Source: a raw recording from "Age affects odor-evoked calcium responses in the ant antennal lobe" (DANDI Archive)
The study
The authors image odour-evoked calcium signals in the antennal lobe of living clonal raider ants (Ooceraea biroi) about two weeks old (nurse-like) or two months old (forager-like), given five general odorants, two alarm pheromones or paraffin oil solvent, to ask whether odour coding differs with age.

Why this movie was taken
It is one of many recordings in the collection, not chosen for what it shows. A 20-day-old worker (young group) received 48% propionic acid, a general odorant; the same ant has other recordings. GCaMP6s is in Orco-positive olfactory sensory neurons, whose axons end in the glomeruli; it brightens when calcium rises. Right antennal lobe, two-photon; up is lateral, right is anterior. Top row: mean of 4 planes 25-70 µm deep; bottom: 4 planes 85-130 µm deep. Left: fluorescence; right: change from the first 3 volumes (dark grey none, brighter a rise, black a fall). 40 volumes, 1.21 s apart, 0-47.18 s; odour triggered 2.4-7.4 s. Pixel 0.385 µm. Glomeruli outside these planes are missed. Planes are aligned in x and y only, so depth shifts can cause flicker or mottling; bleaching is uncorrected.

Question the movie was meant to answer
Does calcium in the sensory axons change around the odour, and if so where, when and for how long?

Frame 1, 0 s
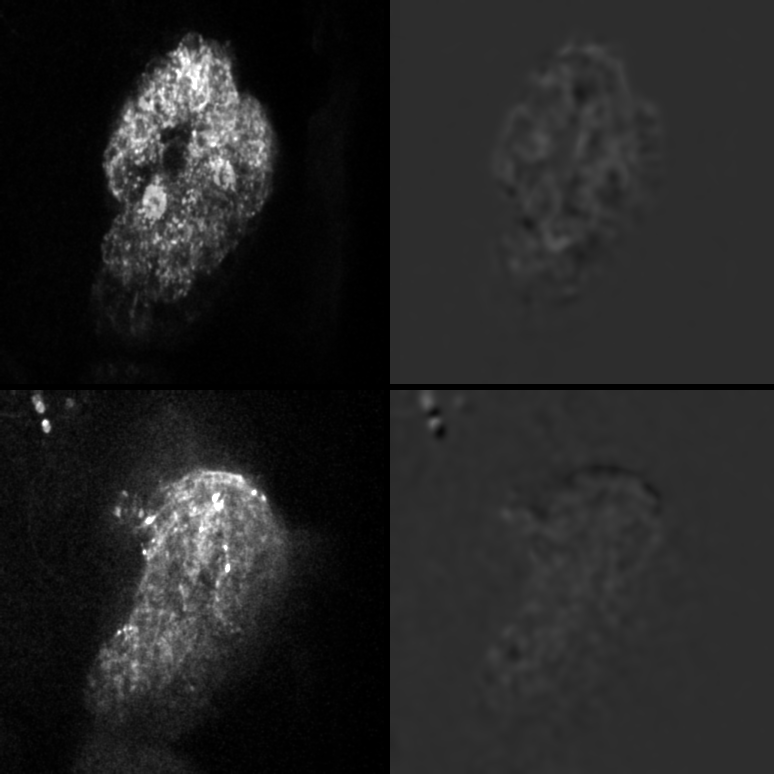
The right antennal lobe is at rest before the odour, with its olfactory sensory axons holding baseline calcium. These neurons sit in the antenna. Odour binding opens receptor channels containing Orco, the neuron fires, and calcium enters its axon terminals and drives transmitter release. In insects generally, axons sharing a receptor converge on one glomerulus, where projection and local neurons read them out, so an odour becomes a pattern of active glomeruli. Clonal raider ants have about 500. GCaMP6s here reports only the sensory input, and propionic acid will test which glomeruli it recruits, and for how long.

In the shallow planes, labelled terminals pack the lobe as granular, closely abutting glomeruli around an unlabelled core, probably tracts or neurites of Orco-negative cells. Two compact glomeruli medial to that core stand out at rest, which could mean denser innervation, more GCaMP or higher resting calcium; brightness alone cannot separate these. The deeper planes are dimmer and more streaked, with a bright lateral rim that may be incoming axons.

The change maps show only faint, mixed mottling and paired light-dark edges, as expected from slight movement. No glomerulus rises as a unit, though this volume is part of its own baseline.

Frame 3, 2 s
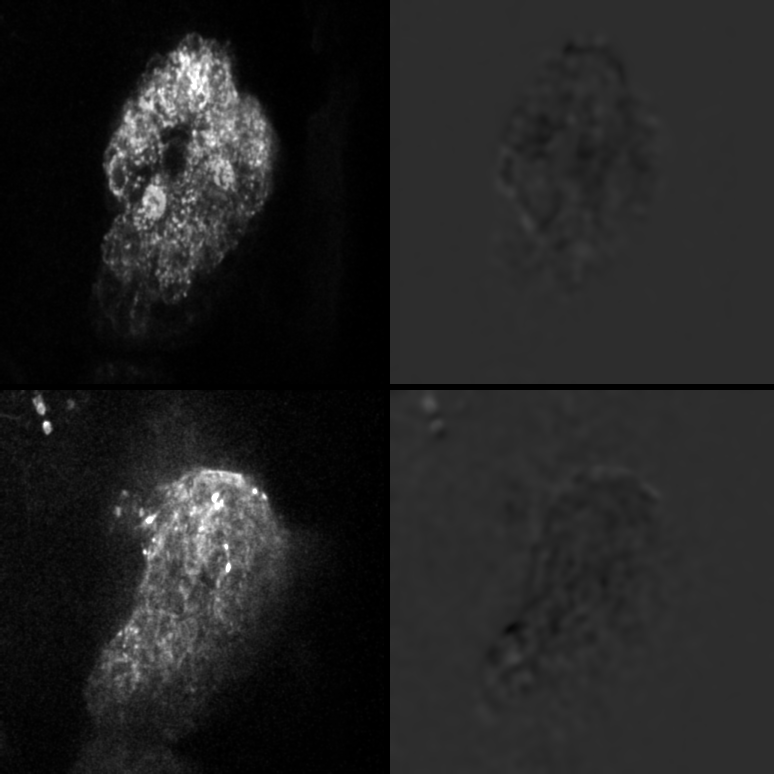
The sensory axons remain at rest, and no glomerulus has started to respond. The odour is only just being triggered as this volume is taken, and vapour must still reach the antenna, bind receptors and drive spikes into the lobe before terminal calcium can rise.

The terminals are very slightly dimmer overall than at the start, in both depth ranges. The patches that dim or brighten differ from volume to volume and do not persist. A medial patch in the shallow planes that was slightly bright at 0 s is dark a second later, then near neutral. Because these three volumes together define the baseline, a rise in one must be balanced by falls in the others, so this is not evidence of inhibition. The ring-like edges of posterior glomeruli, and the light-dark pairs at the deep posteromedial end, fit a small depth shift, perhaps with some bleaching. The two bright medial glomeruli hold steady, so their prominence is a resting property.

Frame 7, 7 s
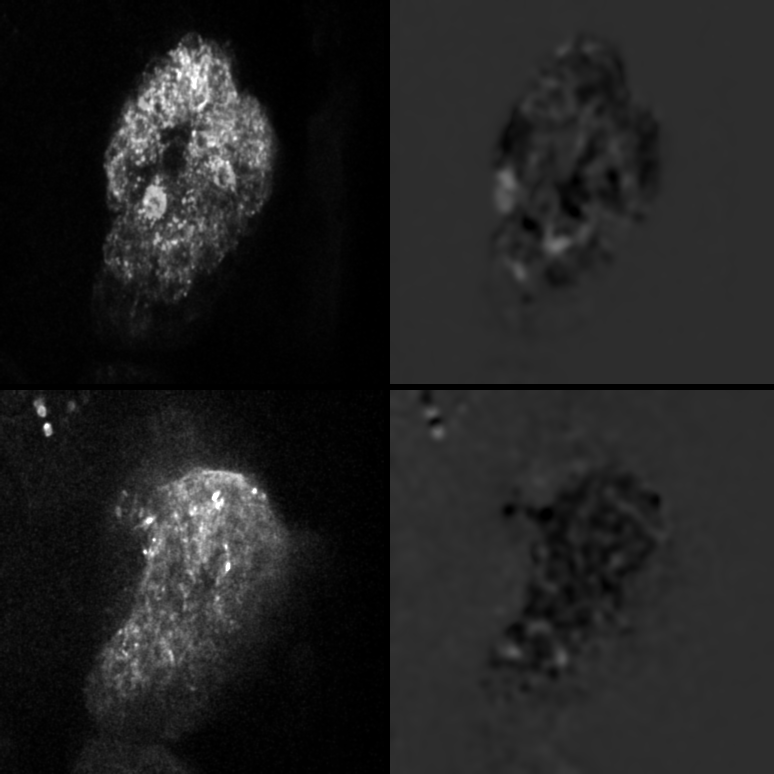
A glomerulus at the posterior edge of the shallow lobe is probably taking up calcium while the odour is on. It is flat at 5 s, about 6% above rest at 6 s and 23% at 7 s, while the lobe as a whole dims by about 6%. The start, 3-4 s after the trigger, leaves time for vapour to arrive, receptors to drive spikes and GCaMP6s to respond. One recruited glomerulus among silent neighbours would fit axons that share a propionic acid-sensitive receptor.

Against this, its profile changes from a hollow ring to a more filled one. Calcium entering terminals throughout the glomerulus could fill it, but so could a different depth being sampled. A small area medial to the two bright glomeruli is a weaker candidate: it is 17% up at 5 s and 25% at 7 s, but stood 15% up and then 11% down before the odour, so part of this is its ordinary flicker. A smaller posteromedial spot also rises at 7 s. The deep terminals mostly dim in a mottled pattern, by about 9%, probably from movement and bleaching; reduced resting calcium cannot be excluded.

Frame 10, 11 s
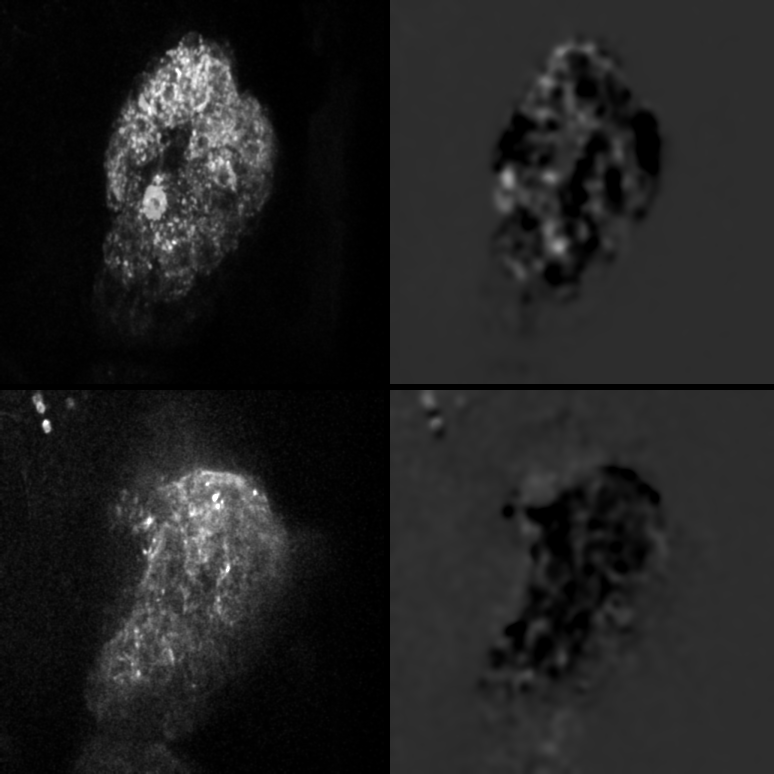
The posterior-edge glomerulus reaches its highest calcium signal just after the odour ends at 7.4 s, at about 30% above rest by 8-10 s, and is starting down at 11 s. A peak this late is still compatible with odour drive, because vapour takes time to clear, firing can outlast it, and GCaMP6s is slow. In carpenter ants, antennal-lobe calcium often needs several seconds to return to baseline after an odour (PMC2841603). The same glomerulus rose at the same time in this ant's other propionic acid recording, while its surroundings changed little, which makes a real response more likely than a chance shift in depth.

Tissue movement is also growing and explains most other changes. The falls deepen along the anterior and posterolateral margins as the small medial area sharpens to its peak. The unlabelled core widens, and the more anterior of the two bright glomeruli loses its ring and dims by about 20%, as if another depth is being sampled. The medial area did not rise in the repeat recording, so it is a poor candidate. Deep posteromedial rises seen at 7 s are gone by 8 s, while the deep terminals darken further. Such widespread loss is weak evidence for inhibition.

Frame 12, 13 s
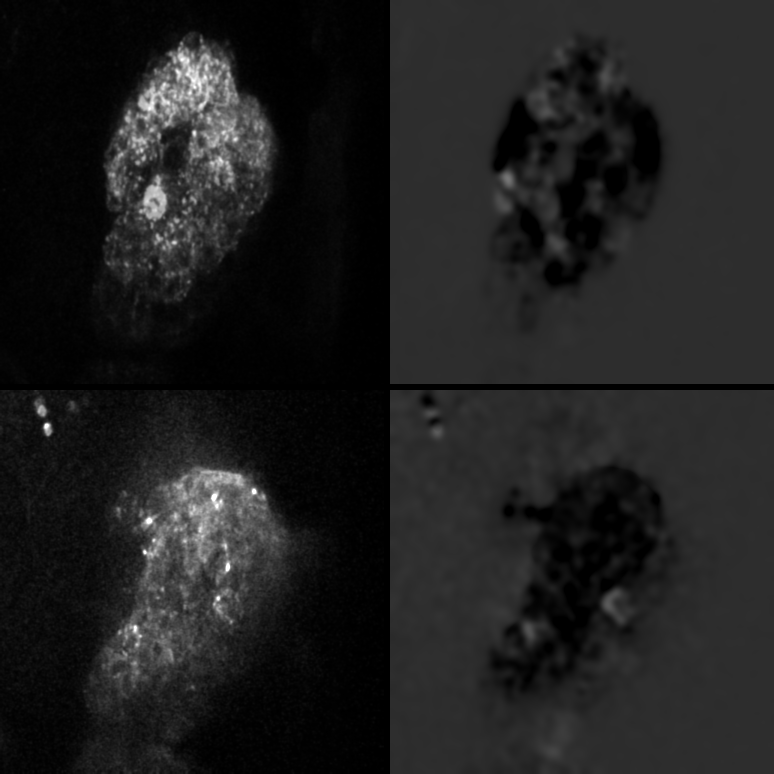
Calcium in the posterior-edge glomerulus is probably being cleared. Its signal falls from about 25% above rest at 11 s to about 7% by 12-13 s, 5-6 s after odour offset; only its lateral part stays clearly raised. The lobe as a whole loses about 6 percentage points over the same time, so general dimming accounts for a minority of the fall. Rise during the odour, peak soon after it and loss within seconds is the sequence expected as axons stop firing.

The medial area also drops steeply between 11 and 13 s, but many neighbouring rises fade with it while the falls at the posterolateral and anterior margins deepen. There a common depth shift explains the fade at least as well.

In the deep planes, a glomerulus-like profile emerges at the anteromedial margin, faint at 11 s and distinct by 13 s. A rise this late would be unusual for axons driven directly by propionic acid. It outlines a curved border as labelled terminals come into view, so a newly sampled glomerulus is more likely than delayed calcium entry.

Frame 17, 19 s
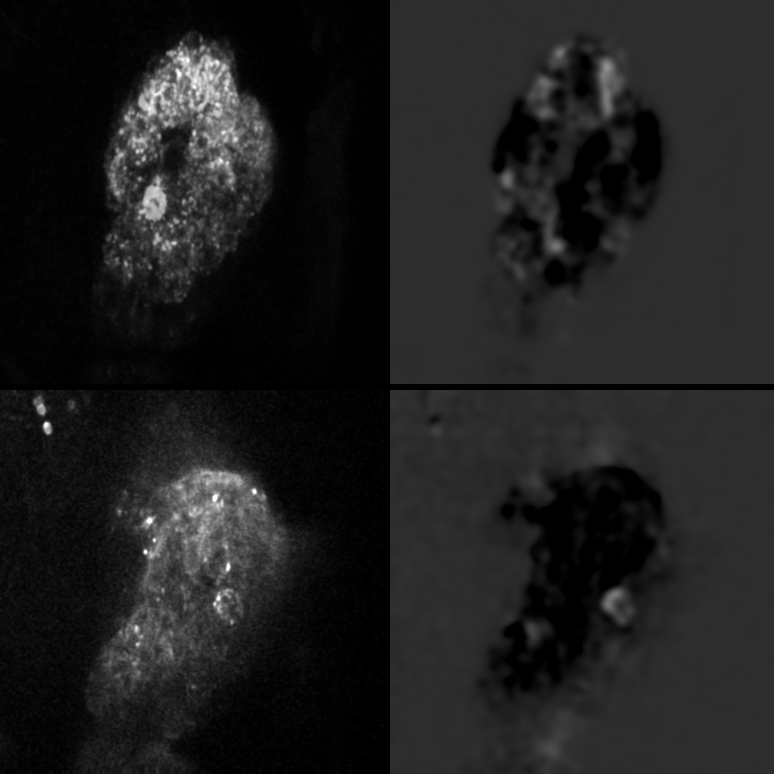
The posterior-edge glomerulus has returned to about its resting level by 16 s and stays within a few percent of it at 17-19 s, 8-12 s after odour offset. This completes a single rise and fall around the odour. Its lateral part still flickers upward as its outline alternates between ring and filled, a reminder that its depth is changing too.

Elsewhere the labelled axons keep passing into different imaging planes. The deep anteromedial profile is now almost a complete rounded glomerulus with granular terminals around its border. Its outline fills in gradually while the surrounding deep lobe darkens, so it is probably a glomerulus moving into view.

A new rise among the shallow anterolateral terminals is faint at 13-15 s, about 20% at 16 s and 30-37% at 18-19 s. It is an elongated strip beside deepening falls, so it is probably a bundle or glomerular border brought into these planes. Delayed, odour-driven calcium entry is less likely but not excluded.

The shallow lobe overall is dimmest at 16 s, about 19% below its start, and then begins to regain brightness. Bleaching alone cannot reverse, so movement or a change in terminal calcium must contribute.

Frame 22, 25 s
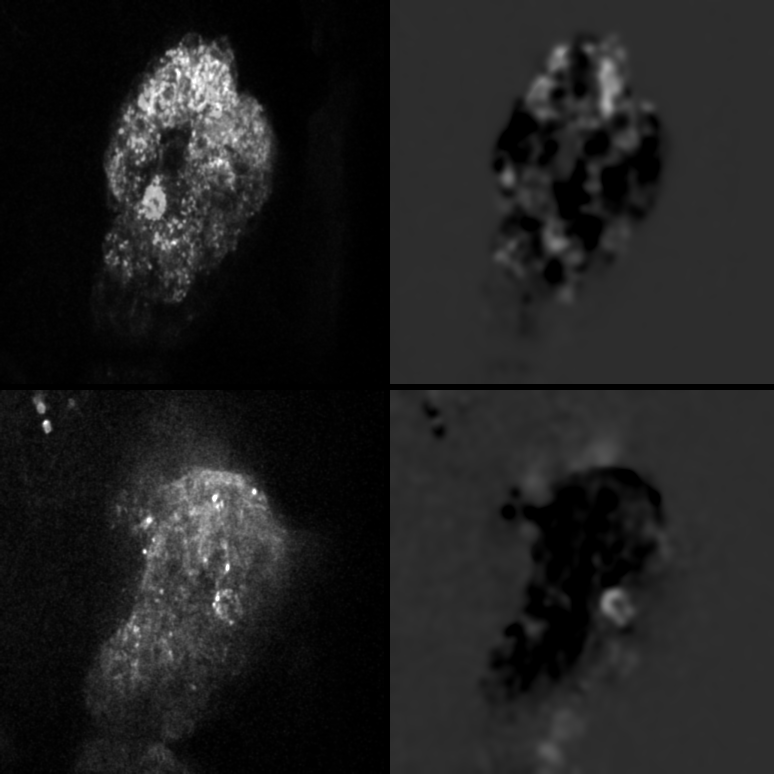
No further sensory axon group shows a calcium response separable from movement 12-18 s after odour offset. The posterior-edge glomerulus averages about its resting level, with only its lateral part wavering. The shallow anterolateral strip keeps brightening with its elongated shape, to about 50% above rest, and the deep anteromedial glomerulus stays elevated with a labelled rim around a darker centre. Terminals refilling with calcium would probably brighten the whole glomerulus, so the ring fits a changed section through its labelled rim.

Among the shallow terminals, the spot medial to the bright glomeruli strengthens at 22 s, weakens by 23-24 s and returns at 25 s. The lateral part of the posterior-edge glomerulus wavers with it. This shared wavering suggests small common movements rather than separate firing, and makes the medial area's earlier fade unconvincing as calcium clearance.

The broad shallow fall partly breaks up, from about 14% below the start at 19 s to 9% at 25 s, and a weak anterior patch appears from about 23 s. The deep terminals stay about 20% dim, so the two depth ranges no longer change together.

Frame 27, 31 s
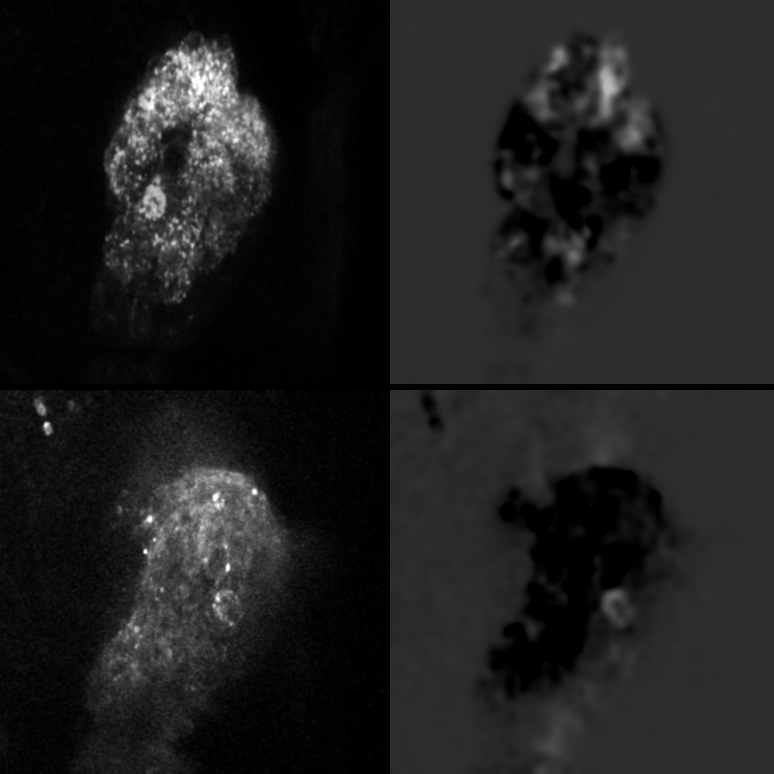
Labelled axons are still moving through the imaging planes 18-24 s after odour offset, and no new group shows a separable calcium response. The shallow anterior patch strengthens to about 30% above rest, most clearly by 30-31 s, beside the persistent anterolateral strip. So late a build-up is unlikely to be direct drive by propionic acid. It coincides with changed anatomy: the lateral ring-like glomerular profiles become more granular, and the bright medial glomerulus shows a more open centre, so new terminals probably entered these planes. Spontaneous firing cannot be excluded.

The deep anteromedial glomerulus loses much of its rise while its labelled rim thins. Calcium clearance could dim it, but a changed section better explains the changed outline. The lateral part of the posterior-edge glomerulus and the medial spot weaken around 27-28 s, recover at 29 s and soften again, supporting shared small movements. Deep terminals remain dim, with bleaching probably contributing.

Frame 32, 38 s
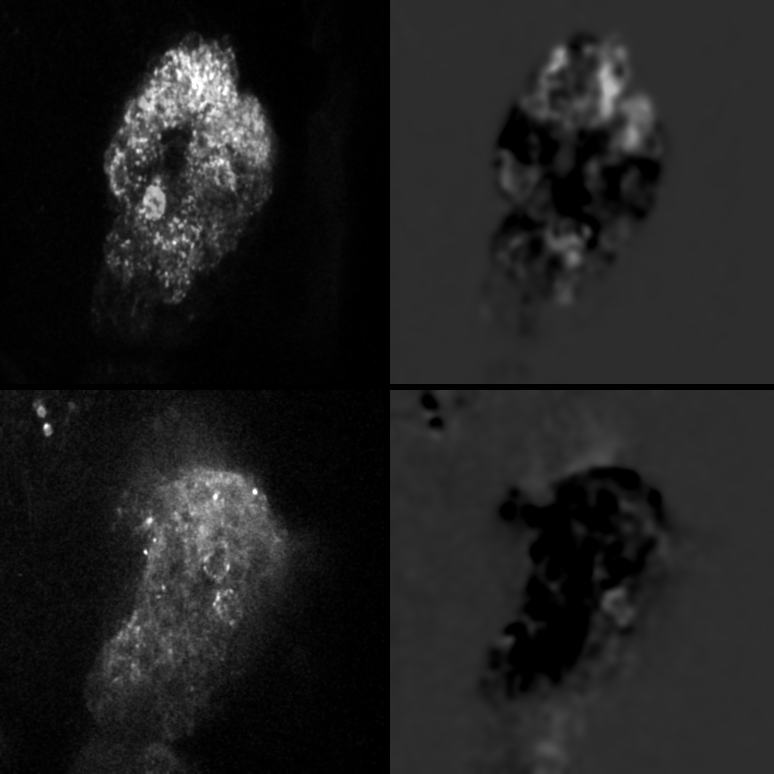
The labelled axons are rocking back and forth through the imaging planes 25-30 s after odour offset, and still no glomerulus shows a new separable calcium response. At 34 s many shallow areas brighten together, including the posterior edge and the medial area, and part of that gain is lost by 35 s; the already bright anterior patch hardly changes and the anterolateral strip dips. In principle a burst of spontaneous input could do this, but the deep anatomy changes in the same volume: the anteromedial glomerulus breaks from a ring into granules, regains its ring by 35-36 s, and is granular again at 38 s. By then a second ring-like glomerulus is visible just lateral to it. Alternating profiles point to movement rather than terminals repeatedly filling and clearing.

The posterior-edge glomerulus is again a hollow oval near its resting level, as it was before the odour. The anterior patch and anterolateral strip remain raised by roughly 40% and 65-70%, without the decay expected after brief propionic acid drive. The shallow lobe is now within about 5% of its starting brightness, whereas most deep terminals stay below baseline.

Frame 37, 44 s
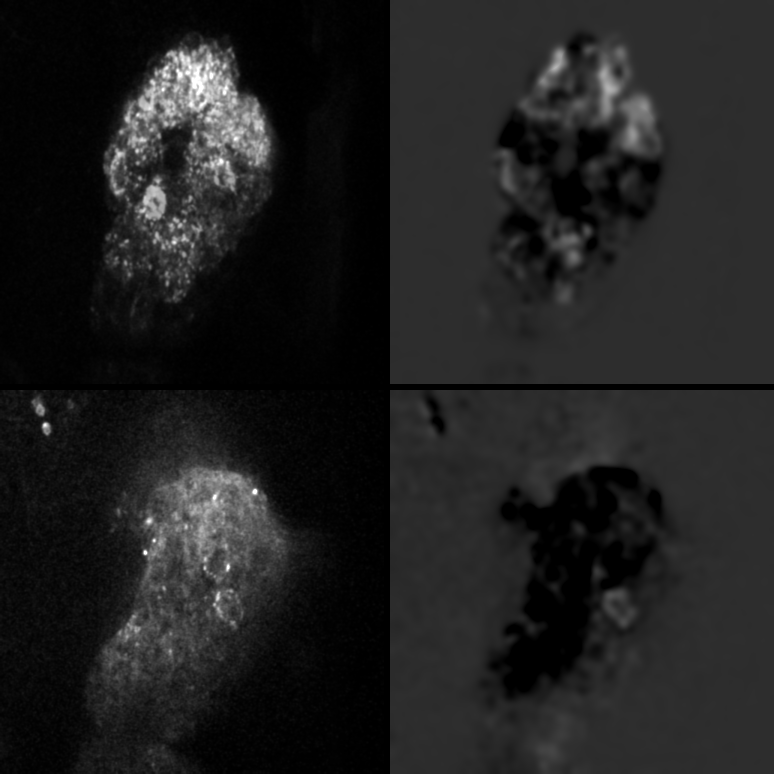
The sensory axons show no further calcium response separable from movement, 31-36 s after odour offset. The map is largely stable apart from small shared shifts. At 39 s the lateral part of the posterior-edge glomerulus and the medial spot brighten slightly while terminals just posteromedial to them darken, and this mostly reverses by 40-41 s. Paired gain and loss within one or two volumes fits displaced terminals better than a burst of firing, since GCaMP6s usually decays more slowly.

The remaining rises increasingly follow anatomy. The deep anteromedial glomerulus changes from granules back to a ring with a dark centre, while the ring lateral to it becomes patchier. The shallow anterior patch stays raised and gains a rounded border, and the posterior-edge glomerulus shows mainly a raised rim. These look like glomerular borders now in different planes, although sustained calcium in the anterior patch cannot be excluded. The anterolateral strip starts to fade, from about 70% to 50-60% above rest, too late and slowly to be the end of the odour response. Deep terminals remain dim, with no sign of recovery from a transient inhibition.

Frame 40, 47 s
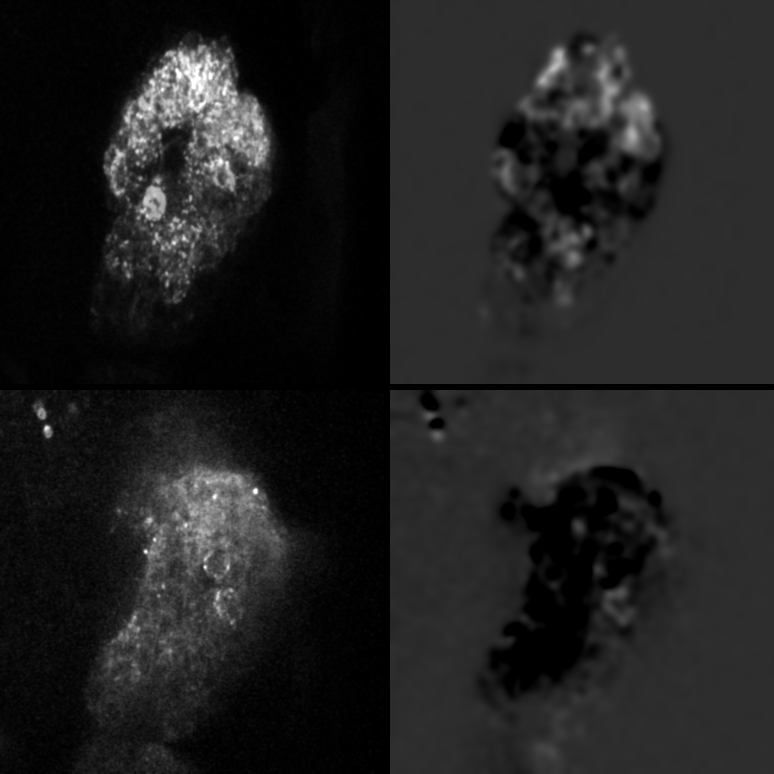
The sensory axons end the recording 36-40 s after odour offset with the lobe still displaced and no late calcium response separable from movement. The lateral part of the posterior-edge glomerulus brightens at 45 s and falls back by 46 s, too briefly to read as sustained firing. At 47 s the deep anteromedial glomerulus loses part of its rim while the one lateral to it keeps an almost complete ring. Bright structures outside the lobe shift in the same volume, so the pair has probably been re-sectioned rather than changing calcium in opposite directions.

The anterior patch is still climbing, to about 45% above rest, while the anterolateral strip has faded from about 70% to 45%; neither follows the odour. The shallow lobe ends within a few percent of its starting brightness but the deep terminals remain about 24% below, probably from displacement plus bleaching.

The brief rise and fall of the posterior-edge glomerulus around the odour is therefore the only likely propionic acid response in these planes. In flies, ionotropic receptors such as Ir75a sense acids (PMC8575457), but Orco-dependent receptors can contribute too: larval attraction to propionic acid depends on such receptors (PMC5660182). Acid input carried by Orco-negative axons would be unlabelled here.

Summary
Olfactory sensory neurons in the antenna carry odour signals to the antennal lobe, where spikes admit calcium into their terminals and drive transmitter release. Here GCaMP6s reports only the Orco-positive input. At 0-2 s these axons showed resting fluorescence, with two compact medial glomeruli already bright. A glomerulus at the posterior edge of the shallow lobe began to rise at 6 s, peaked about 30% above rest at 8-10 s and was back near rest by 16 s. This is probably terminal calcium driven by the odour. A small medial area also rose from 5 s, but it had swung as far down and up before the odour and kept wavering to the end, so movement explains it better. A deep anteromedial glomerulus emerged between 11 and 19 s, and a second ring lateral to it was visible by 38 s. A shallow anterolateral strip rose from 13-16 s, reached about 70% near 38 s and faded to 45% by 47 s; an anterior patch built up from 23 s and was still climbing. The shallow lobe dimmed by 19% at 16 s and then recovered almost fully, while the deep terminals dimmed by about 24% and did not recover. Changing outlines show that the lobe moved through the imaging planes, with bleaching probably adding to the deep dimming.

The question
Calcium probably does change around the odour, in one place: the posterior-edge glomerulus, from about 6 s (3-4 s after the trigger) until 13-16 s. The rise at 7-11 s and its loss by 13-16 s are larger than the change in the lobe as a whole. In this ant's other propionic acid recording the same glomerulus rises at 6 s, peaks near 10 s and returns by about 19 s, while the tissue section changes little; in its ethylpyrazine recording it shows only a small, lasting rise. The timing also matches the onset and peak of a clear response to isopropanol in another ant. The reservation is that in this movie the glomerulus turns from a hollow ring to a filled profile as it brightens, so the size of the calcium change is uncertain. The large late rises (19, 38 and 47 s) accompany changed anatomy or build up too late for ordinary direct drive. The movie argues against a strong, widespread, odour-locked rise in these planes, but cannot exclude weak activation, inhibition or input elsewhere.

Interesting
1. Two shallow medial glomeruli are bright before the odour, and the more posterior stays bright throughout. They may receive denser axons, express more GCaMP or hold higher resting calcium. I am confident of the brightness, not the cause. A calcium-insensitive co-label and axon counts could separate these.

2. Deep anteromedial glomeruli show labelled rims around dark centres (19, 38 and 47 s). Orco-positive axons may terminate mainly in an outer shell, as sensory axons do in honeybee glomeruli (PMC4148592), leaving the core to other neurites. I am moderately confident of the rims; plane averaging limits the rest. High-resolution stacks with synaptic and projection-neuron labels would test it.

3. The shallow lobe dims to its lowest at 16 s and then recovers. A similar dip and at least partial recovery appear in three other propionic acid recordings, one from this ant and two of young ants, whereas this ant's ethylpyrazine recording dims steadily. The acid may evoke a body movement that displaces the brain, or lower resting activity in many axons. I am confident of the dip, but not of its cause. Solvent and no-stimulus trials with a structural marker, three-dimensional registration and simultaneous body video would test it.

